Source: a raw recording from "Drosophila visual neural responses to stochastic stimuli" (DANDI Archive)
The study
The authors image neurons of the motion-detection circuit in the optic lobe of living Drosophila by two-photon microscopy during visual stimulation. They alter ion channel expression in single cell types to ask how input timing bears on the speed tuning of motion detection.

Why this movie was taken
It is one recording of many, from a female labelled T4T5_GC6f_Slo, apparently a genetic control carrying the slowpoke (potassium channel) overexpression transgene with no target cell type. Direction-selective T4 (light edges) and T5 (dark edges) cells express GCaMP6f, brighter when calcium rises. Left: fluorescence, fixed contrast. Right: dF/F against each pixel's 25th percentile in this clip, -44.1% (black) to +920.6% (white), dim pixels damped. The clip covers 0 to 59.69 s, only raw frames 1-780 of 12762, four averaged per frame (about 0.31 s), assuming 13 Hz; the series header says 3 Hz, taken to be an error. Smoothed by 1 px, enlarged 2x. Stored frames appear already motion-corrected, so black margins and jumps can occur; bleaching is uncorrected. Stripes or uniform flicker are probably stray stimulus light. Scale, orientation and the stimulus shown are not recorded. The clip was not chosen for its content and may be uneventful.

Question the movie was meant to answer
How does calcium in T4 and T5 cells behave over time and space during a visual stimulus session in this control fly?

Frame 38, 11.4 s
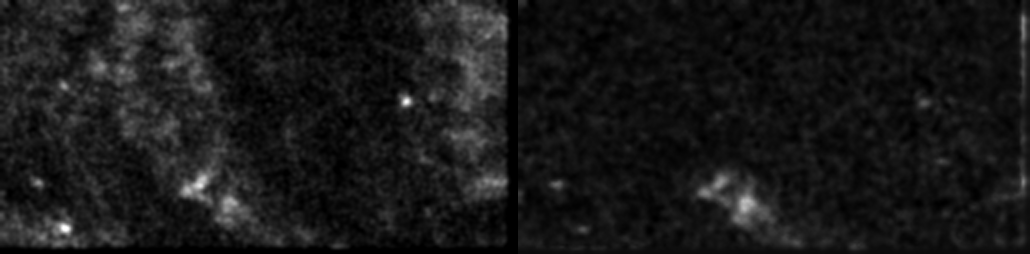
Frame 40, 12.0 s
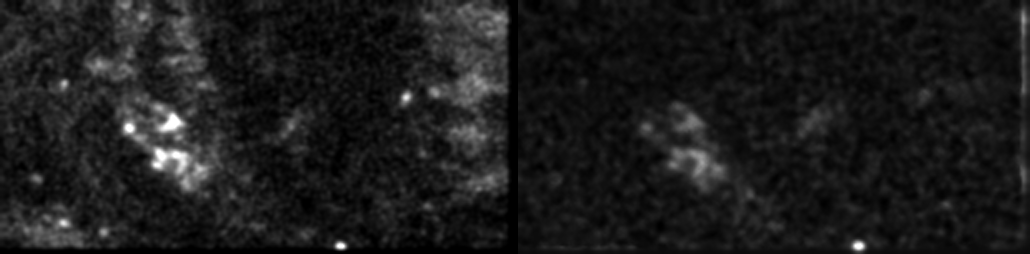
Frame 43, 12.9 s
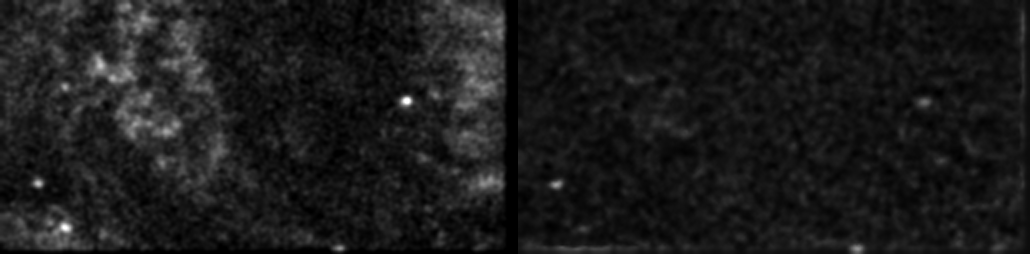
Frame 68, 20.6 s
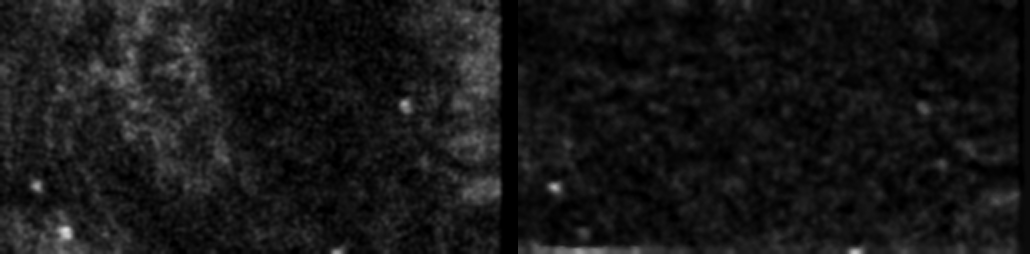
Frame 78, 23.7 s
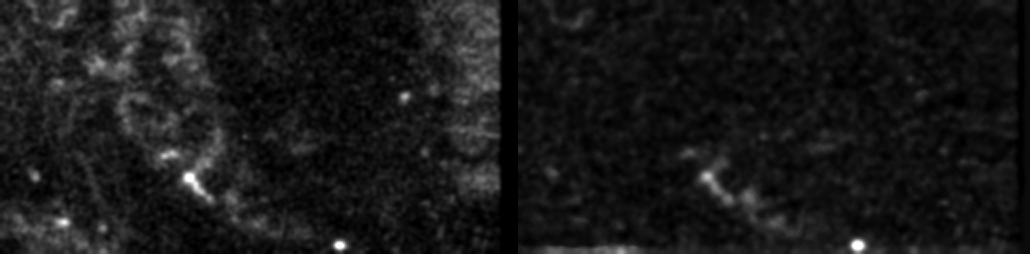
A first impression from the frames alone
The two complete inward waves recruit partly different neurites, and the third looks like the first. Seen: at 11.4 s the tip holds two broad, mottled clumps. At 23.7 s the same place instead shows a sharp node with a thin tail. At 59.7 s the two broad clumps return in nearly the same form. Farther in, at 12.0 s a triangular spot, a separate round spot and a horseshoe light up, whereas at 24.3 s a rod and a round spot light up, the rod lying roughly between the places active before. Inference: the two waves could be opposite edge polarities, so that T4 terminals dominate one and T5 terminals the other, interleaved in one layer. The full sequence would then repeat after about 48 s, not 12 or 24 s. Small focal changes between waves are the main rival.

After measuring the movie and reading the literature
Two calcium sweeps peak in different nerve endings
In one fly, two sweeps of activity 12 seconds apart cross the same strip of motion-sensing tissue but peak in partly different nerve endings, and the start of a third sweep looks more like the first; alternating light and dark edges could explain this, but what the fly saw was not recorded.

The cause cannot be tested in this clip. There is no stimulus log, no fly with only T4 or only T5 labelled, and only one full example of each wave. What follows is a description of single events, plus an inference.

In this fly, calcium waves enter the motion-sensing patch from its lower tip at about 11.4, 23.7 and 59 s. The first two follow the same path at about the same speed, within 1-3.5 px sideways, while an opposite-going wave runs in a band 18-20 px away. Yet their bright spots differ: phase-matched correlation is 0.70, overlap of strong pixels is 0.23-0.42, and spots differ about three-fold in both directions even allowing 2 px of misplacement. Averaging four raw frames could halve a peak but not produce this.

The third wave is cut off, so only its tip can be compared. It correlates at 0.88 with the first and at 0.77 with the second. The bootstrap for the first-third against the first-second contrast excludes zero in two forms, but for the first-third against the second-third contrast it only just does or touches zero. Most pixels of the second wave are next to pixels of the first, and with heavy smoothing all three look alike. The difference is fine-scale and incomplete.

Focus change is unlikely, because reference tissue matches better between waves one and two than between one and three. Ordinary trial-to-trial variation is less well excluded, because there is no true repeat.

Of five other flies, two show the same ordering (one with large image jumps) and three do not; two of those three nominally go the other way, though with stripes or weak responses. Bursts at similar frames in several flies point to a shared visual schedule in steps of about 12 s. A full cycle of 48 s is only suggested: activity in the first 12 s recurs at 12, 24 and 48 s about equally (0.42, 0.50, 0.44).

T4 and T5 cells of one direction subtype end in the same layer (PMC5582866), and published work sorts such terminals into light- and dark-edge types with moving edges (PMC8769539; PMC13211874). Alternating edge polarity is therefore the simplest reading, about 60% likely. A same-polarity stimulus of another kind remains possible, and one branch active in both waves shows that separation is not complete. The source paper could not be read. Nothing new beyond known T4/T5 intermingling is claimed.

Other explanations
1. Same polarity but another stimulus difference (direction a little off, contrast, width, speed), recruiting another subset (about 20%). For: stimulus unknown; w1 is broader and stronger; small 1-3.5 px sideways offset. Against: same path and speed. Not excluded.
2. Trial-to-trial variability or adaptation of one population (about 10%). For: no true repeats to measure it; w2 and w3 also resemble each other. Against: two-way crossover of about 3-fold, return of the w1 tip pattern, same ordering in 2 other flies.
3. Focus or motion change (about 8%). For: focus drifts over the clip and registration jumps 1.5 px within w2. Against: reference tissue matches better for w1-w2 (0.93-0.97) than w1-w3 (0.87-0.95), opposite to the activity; shifts do not restore overlap.
4. Spontaneous waves (about 2%). Against: bursts fall at similar frames in several flies.

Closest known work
Nearest: PMC8769539 (opened, passages). It images GCaMP6f in T4/T5 axon terminals with moving ON and OFF edges, groups pixels within each layer as ON or OFF, and shows T4 and T5 maps separately. Same: separate ON- and OFF-preferring terminals in one layer. Different: known stimulus and averaged repeats. All that is left here is an unlabelled example of single sweeps.
PMC13211874 (opened, passages): clusters single T4 and T5 terminals from responses to ON and OFF edges in four directions; a different question.
PMC5582866 (opened, passages): T4 and T5 of one direction subtype share a layer; no terminal maps of single sweeps in the passages read.
PMC5047565 (opened, passages): grating motion in T4/T5 terminals; polarity not separated in the passages read.

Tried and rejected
Image shift: Jaccard barely rises over 4 px. Focus difference: goes the wrong way in reference regions. Scaling of one map: two-way crossover. Different layers: rejected for w1 and w2, true of the outward wave.
Processing: four-frame averaging (0.31 s) with a wave moving about 16 px per frame can give different snapshots at different phases, and can split one response over two frames, lowering it by up to about half. Peak-over-frames maps were used; a factor of 2 does not explain the roughly 3-fold, two-way differences. Display saturation compresses bright peaks but would hide differences. Registration: correlations hold unshifted (0.84, 0.68, 0.71 for 13, 12, 23). Excerpting did cut w3 and prevents a test of repetition.
Went against or was uninformative: a pooled lag test over all strong frames did not favour 48 s (0.44 at 12 s, 0.38 at 48 s here, and -0.29, -0.22 at 48 s in 3194 and 3193, affected by drift). My earlier statement that a 48 s cycle was well supported is withdrawn.

